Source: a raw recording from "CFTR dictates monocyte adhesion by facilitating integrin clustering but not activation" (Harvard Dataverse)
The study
The authors ask how CFTR, the chloride channel mutated in cystic fibrosis, affects monocyte adhesion and the integrins involved. Flow-chamber recordings were made on three days, with or without the chemokine CCL2 and with 0, 10 or 50 µM CFTR inhibitor.

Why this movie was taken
It is one of many fields recorded to compare these conditions; it was not chosen for its content and may be uneventful. Here: no CCL2 (inferred from the folder label), 10 µM inhibitor (compound and timing not recorded), 15 September 2022. The paper describes a chamber coated with P-selectin and ICAM-1. The monocytes' source is not recorded for this assay. Single transmitted-light view with DIC-like relief, no fluorescence; integrins are not labelled. The dark band near the bottom appears to be the channel wall. Flow runs right to left (inferred). Shear stress and time since flow began are unknown. 30 raw frames, 0.1 s apart (inferred), 0 to 2.9 s; 512 x 512 pixels, about 0.97 µm per pixel (inferred). Fixed contrast, no registration or shading correction. 'Adherence' is the assay name, not a description of each cell. So short a clip cannot show long-term behaviour.

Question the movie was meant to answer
How do monocytes treated with CFTR inhibitor, without CCL2, behave on the coated surface under flow?

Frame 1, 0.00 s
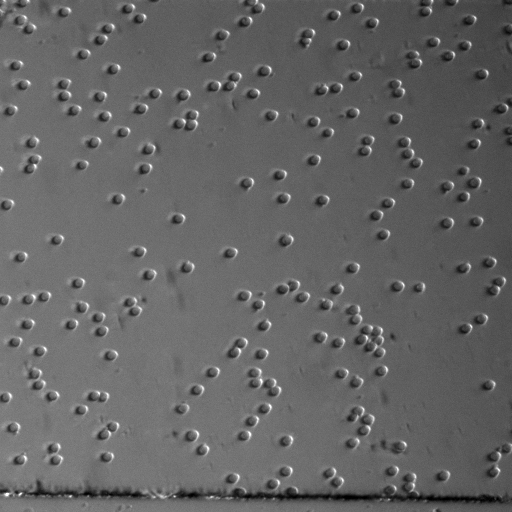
These monocytes sit on a surface that stands in for inflamed vessel wall, where recruitment normally proceeds in steps. From other work, PSGL-1 on the cell forms brief, force-bearing bonds with P-selectin, so the cell tethers and rolls along with the flow. Integrins such as LFA-1 (αLβ2) and Mac-1 (αMβ2) then grip ICAM-1, and chemokine signalling shifts them to a high-affinity state that stops the cell. Here CCL2 is absent, so P-selectin probably carries most of the load. Integrins may still help: in human neutrophils, P-selectin bound to PSGL-1 extends nearby β2 integrins within a second, and these can slow rolling on ICAM-1 (PMC9692129). The inhibitor asks whether blocking CFTR, a chloride and bicarbonate channel, changes that balance. Other work reports that CFTR-deficient monocytes cluster their integrins poorly although activation is normal (PMC13685610); neither process is visible here.

At this moment roughly 190 monocytes lie at or close to the coated surface, in similar focus. Almost all are round and about 12 µm across, with no obvious spreading or leading edge, so they have not visibly polarised for crawling. Many are single, but others form pairs, short strings and a tight cluster. Bound cells may have captured passing neighbours, as leukocytes can through L-selectin and PSGL-1, or the cells may simply have landed close together. One frame cannot separate rolling from firm arrest; displacement along the flow over the next seconds will.

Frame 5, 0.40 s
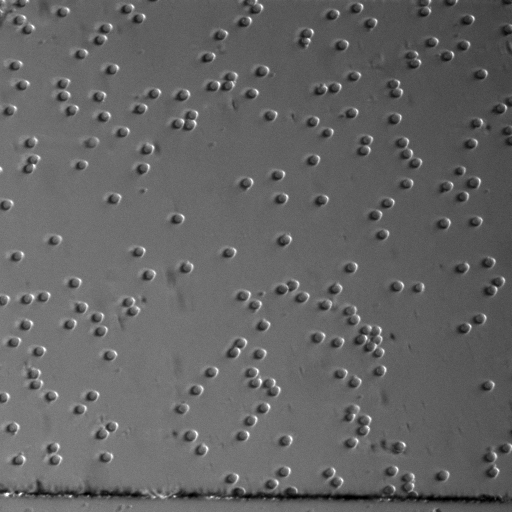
The monocytes are mostly creeping downstream rather than firmly arrested: a typical cell shifts about 1 µm in 0.4 s, or 2 to 3 µm/s, and a faster minority cover roughly 3 to 5 µm, or about 8 to 13 µm/s. The surface marks stay put, so this is not stage drift. Free cells cross the field as faint streaks at 2 mm/s or more, so the creeping cells are held back by the surface. Such slow travel fits rolling on P-selectin, with PSGL-1 bonds breaking at the rear as new ones form ahead, although cell rotation is not resolved. A few monocytes barely move; arrest and a brief pause in rolling look alike over so short a time. Neighbours in the same small group advance by different amounts, so bond number or lifetime probably varies from cell to cell.

The upstream monocyte of a touching pair swings sideways and is gone by 0.30 s, leaving a streak that runs past its partner and downstream. Its last bonds therefore probably failed and the free stream carried it off. Another single cell looks faded at 0.40 s with a similar streak ahead of it, so it is detaching during the exposure. Any role of CFTR inhibition needs the untreated comparison.

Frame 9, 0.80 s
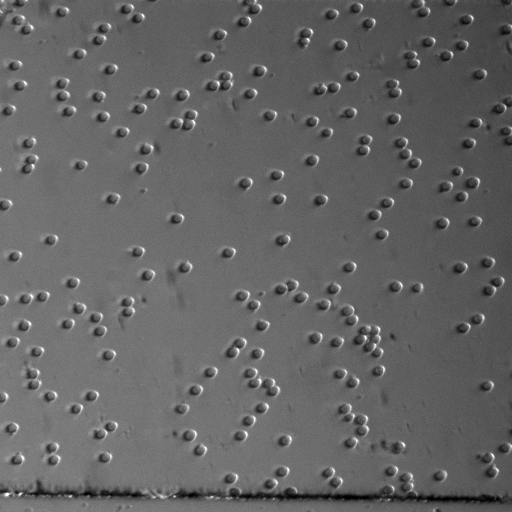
The monocytes keep rolling slowly, but one pair shows how uneven that travel is. One partner lunges about 5 µm downstream between 0.40 and 0.50 s, creeps roughly 2 µm more, then nearly stops, while the cell it touches hardly moves. This catch-and-release pattern fits a load-bearing P-selectin–PSGL-1 tether failing and other bonds taking the load within a tenth of a second. Separation from the neighbour could also have freed it, and nothing shows whether integrins helped catch it.

Most monocytes advance only about 0.5 to 2 µm over this interval, and a few cover 4 to 5 µm. Some barely shift, so they may be arrested or between steps. The tight cluster moves about 1 µm with its arrangement kept, so its members are well matched in speed or joined to one another.

The faded monocyte is gone by 0.50 s without reappearing nearby, which supports detachment. Bond failure can therefore end in recapture or loss, although loss remains rare here.

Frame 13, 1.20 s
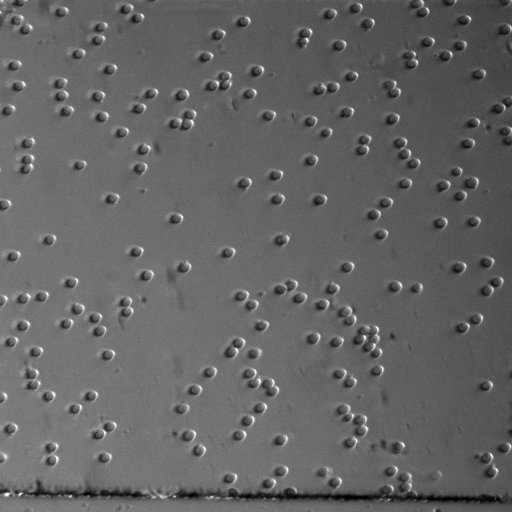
The rolling population stays largely bound, but adhesion now fails for two monocytes together. A touching pair at the field's margin creeps along until 1.10 s, and by 1.20 s both are gone while the cell just downstream remains. Long streaks ahead of their old position show that the free stream swept them off. Their joint loss suggests they were physically coupled, so when one cell's P-selectin bonds failed, the extra drag could have pulled its partner free. A collision with a passing cell could also have dislodged them.

Near the channel wall, one monocyte creeps until 1.10 s, then slips about 14 µm by 1.20 s. It now lies partly outside the field, so recapture cannot be judged yet. Another, also near the wall, has moved about 5 µm and turned faint at 1.20 s, with a streak leading downstream, so it is lifting off. That streak heads for a bound monocyte about 100 µm away, which shifts about 3.5 µm in the same 0.1 s. A cell torn loose may thus knock others forward, although an independent slip is possible.

Most others advance only 0.5 to 2 µm and remain round, with no visible spreading.

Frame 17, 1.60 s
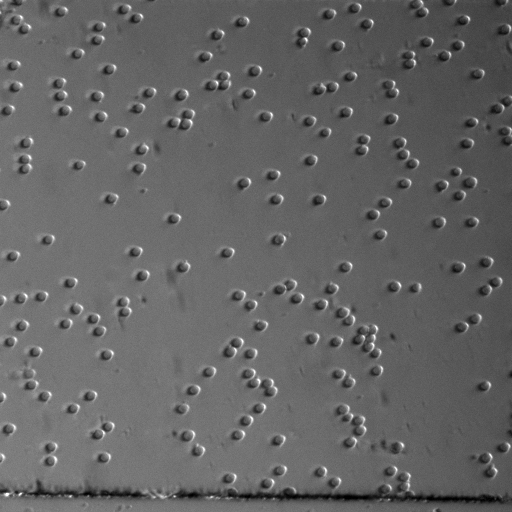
Most monocytes keep their grip and roll slowly, advancing about 1 to 1.5 µm in 0.4 s, while a faster minority covers 3 to 4 µm. A few show almost no displacement, but that still cannot separate integrin-mediated arrest from a long-lived P-selectin bond.

The faint cell near the channel wall is gone by 1.30 s, and a streak now runs downstream along its path at about 2.5 mm/s, confirming that it joined the free stream. Recapture is also visible. The cell that slipped to the field's edge is still there at 1.60 s, creeping again, so its bonds re-formed after about 14 µm. A monocyte that looked smeared at 1.20 s, just behind a touching pair, is sharp by 1.30 s and then creeps again. Its smear was therefore probably a slip during the exposure, after which remaining or new bonds took the load. So faintness or smearing alone does not predict loss.

In another pair, one partner creeps until 1.50 s, then turns faint at 1.60 s with a smear reaching about two cell diameters downstream, while its neighbour stays sharp. It has lost its hold, but whether it will detach or be caught is open. Touching cells thus need not share the same fate.

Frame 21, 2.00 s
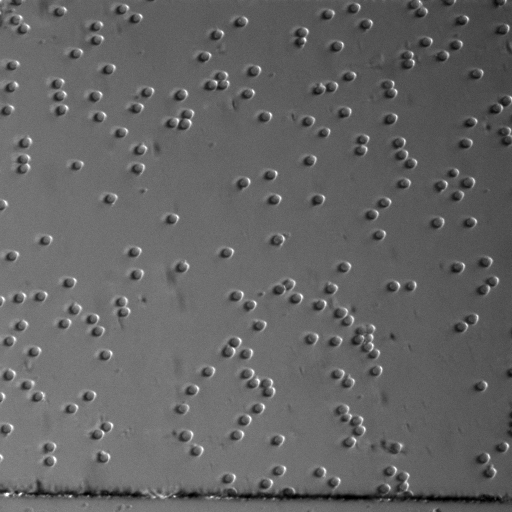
The partly detached monocyte was recaptured: the cell that faded at 1.60 s beside its neighbour is sharp again by 1.70 s, about 18 µm downstream of where it sat at 1.50 s. It then moves only about 2 µm by 2.00 s. Its stretched, faint image at 1.60 s was therefore a fast slip caught during the exposure, not a loss. A jump longer than a cell diameter suggests that most bonds failed together; in neutrophils rolling on P-selectin, each broken membrane tether gives a forward jump, and several breaking at once give a large one (PMC4928115). The cell probably stayed within reach of the coating, where new P-selectin–PSGL-1 bonds, or an unseen membrane tether, stopped it; a contribution from integrins cannot be excluded.

A nearby monocyte shows a smaller version, lunging about 4 to 5 µm from 1.70 s, blurring at 1.80 s, then creeping again by 1.90 s.

I see no clear loss from within the field this time. Most cells creep 0.5 to 2 µm and stay round, so recapture currently keeps the rolling population bound without visible spreading.

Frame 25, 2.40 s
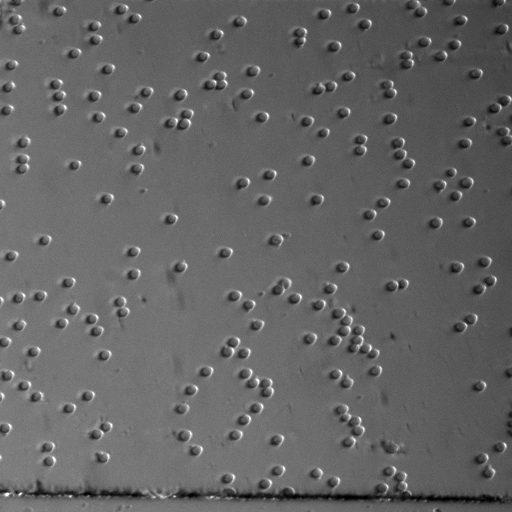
Bond turnover is now rearranging the cluster from within, so the earlier idea that its cells were joined or well matched in speed no longer holds. Two adjacent members slip about 10 µm downstream between 2.00 and 2.10 s while three others barely advance. The sixth is smeared at 2.10 s and sharp by 2.20 s, about 13 µm downstream and shifted sideways, so it has passed around a neighbour and closed a gap. All six are still bound at 2.40 s, so any cell–cell attachments are weak or short-lived.

Upstream, one monocyte blurs at 2.20 s, covers about 7 µm in all and halts against its neighbour by 2.30 s. New P-selectin bonds or contact with that neighbour could have stopped it; bumping can therefore make pairs without secondary capture. A solitary monocyte also advances about 10 µm over this interval, nearly 6 µm of it in the last 0.1 s, so slips do not need a touching partner.

A monocyte near the wall looks less distinct while creeping only about 3.5 µm across surface marks, which suggests overlap rather than a slip. Most others creep about 1 µm, without visible spreading. At 2.40 s the faint streak of a free cell runs in from upstream and ends at a bound monocyte.

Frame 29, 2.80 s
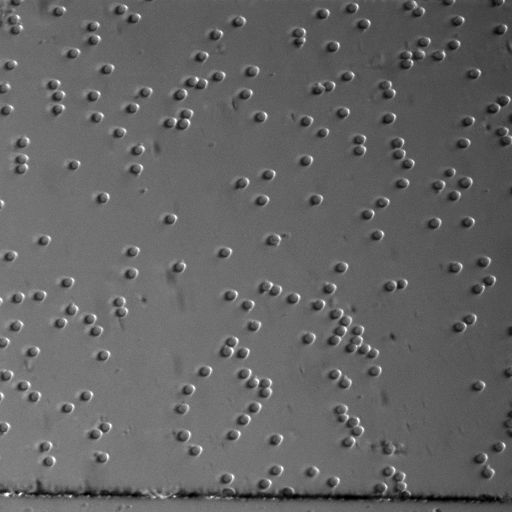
The rolling monocytes gain a member while bond failure keeps reshuffling neighbours. A new monocyte is held by 2.50 s just downstream of the bound cell where the free cell's streak ended at 2.40 s, so it was captured from the stream. It moves only about 1 µm by 2.60 s, slips about 8 µm by 2.70 s with a blur, and has crept about 2 µm more by 2.80 s, close to a pair. Its first bonds were therefore short-lived. Arrival against a bound cell fits secondary capture, through L-selectin and PSGL-1 or simply by slowing it near the coating, although direct capture on P-selectin is possible.

Two members of a triplet slip about 16 to 18 µm together between 2.50 and 2.70 s, blurring at 2.60 s, and stop still touching while the third stays behind. They may be joined to each other, though equal drag on neighbours released together is possible. In another pair, one cell slips about 14 µm past its barely moving partner over the same 0.2 s, also blurring at 2.60 s, and is held just downstream, so contact there does not bind them firmly.

I see no clear loss within the field. Most others creep about 0.7 to 1.6 µm and stay round, without visible spreading.

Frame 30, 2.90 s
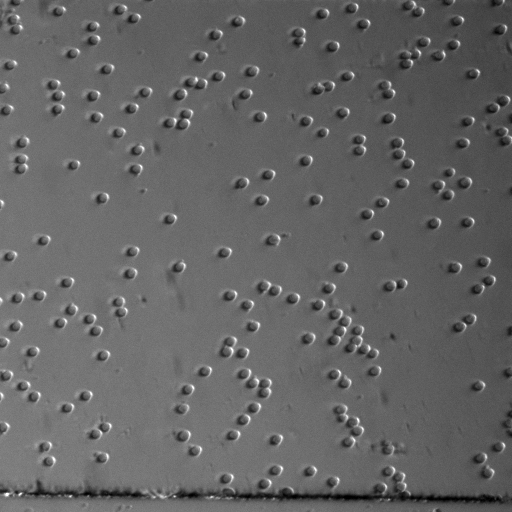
Most monocytes hold their bonds through this last 0.1 s, advancing only about 0.2 to 0.4 µm, while a few slip. In a loose group of four upstream, one cell jumps about 6 µm while its neighbours barely move. It stays sharp, so it is probably still near the surface after losing some of its load-bearing P-selectin bonds, but the clip ends before recapture or loss can be seen. The newly captured monocyte advances another 3 to 4 µm and closes on the downstream pair, so it has not yet settled into the slow creep of its neighbours. The large cluster keeps its arrangement, and I see no clear loss.

Over 2.9 s, these inhibitor-treated monocytes mostly creep, with occasional slips, frequent recapture and rare detachment. This fits P-selectin-supported rolling without CCL2, although rotation and integrin activity remain unseen. Only one of about 175 cells followed throughout stays still, so the cells that barely move over a few tenths of a second are mostly pausing rather than arrested, and none visibly spreads. Whether CFTR inhibition shaped this balance requires the matched untreated and CCL2 fields.

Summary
Monocytes meet a coating of P-selectin and ICAM-1 under flow. From other work, short-lived PSGL-1 bonds to P-selectin let cells roll, while activated integrins gripping ICAM-1 stop them. Roughly 190 round monocytes are on the surface at 0.00 s. Most creep downstream throughout, at a median of about 3 µm/s; about a tenth exceed 5 µm/s and only one stays still. Free cells pass as streaks at 2 mm/s or more, so the creeping cells are held by the surface. This fits slow rolling, although rotation is not resolved. Adhesion sometimes fails: a member of a pair leaves by 0.30 s, a faded cell is gone by 0.50 s, two touching cells leave by 1.20 s, and a faint cell is gone by 1.30 s. Failure can also end in recapture, as when one monocyte slips about 18 µm between 1.50 and 1.70 s and then creeps again. Cluster members slip and rearrange from 2.00 to 2.20 s, and a cell from the stream is captured at 2.40 to 2.50 s. No cell visibly spreads or polarises by 2.90 s.

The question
Partly. With 10 µM inhibitor and no CCL2, most monocytes in this field stay attached but keep creeping downstream, pausing and sometimes slipping, with five losses and one capture seen inside the field. Comparing 0.00, 0.80, 1.60, 2.40 and 2.90 s shows the slow travel; 0.20 to 0.50 and 1.10 to 1.30 s show detachment, and 1.50 to 1.70 s shows recapture. Near-complete arrest is rare, one of about 175 cells, and lasting arrest cannot be judged in 2.9 s. Measured the same way, one same-day field without inhibitor or CCL2 creeps at a similar median of about 3 µm/s, while in one with CCL2 most tracked cells stay still. Another field of the present condition, far more crowded, creeps at about 1.6 µm/s, so single fields cannot show whether CFTR inhibition changed rolling or arrest, or which integrins act. That needs many matched 0, 10 and 50 µM fields with and without CCL2, known shear and integrin-blocking antibodies.

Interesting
1. One solitary monocyte shows no measurable displacement from 0.00 to 2.90 s while cells about 25 µm away creep. Its integrins may already be active without CCL2, or it may sit on a sticky patch. The stillness is clear; its cause is a guess. Blocking β2 integrins, imaging longer and tracking later cells over the same spot would separate these.

2. The longest slips end after about 14 to 18 µm, more than a cell diameter, and are followed by slow creep; others stop after 4 to 10 µm. Membrane tethers could set how far a cell runs: neutrophils on P-selectin pull tethers 2 to 30 µm long and jump when one breaks (PMC4928115). Spacing of strong bonding sites could also do it. The slips are clear, but so few and so varied do not establish a preferred length. Faster imaging with a membrane dye, at several P-selectin densities, would test it.

3. Touching monocytes sometimes slip or leave together, yet other pairs separate. Coupling may be weak L-selectin–PSGL-1 adhesion or merely shared flow and collision. My confidence in coupling is low. Compare joint slips with chance expectation, with and without L-selectin blockade.

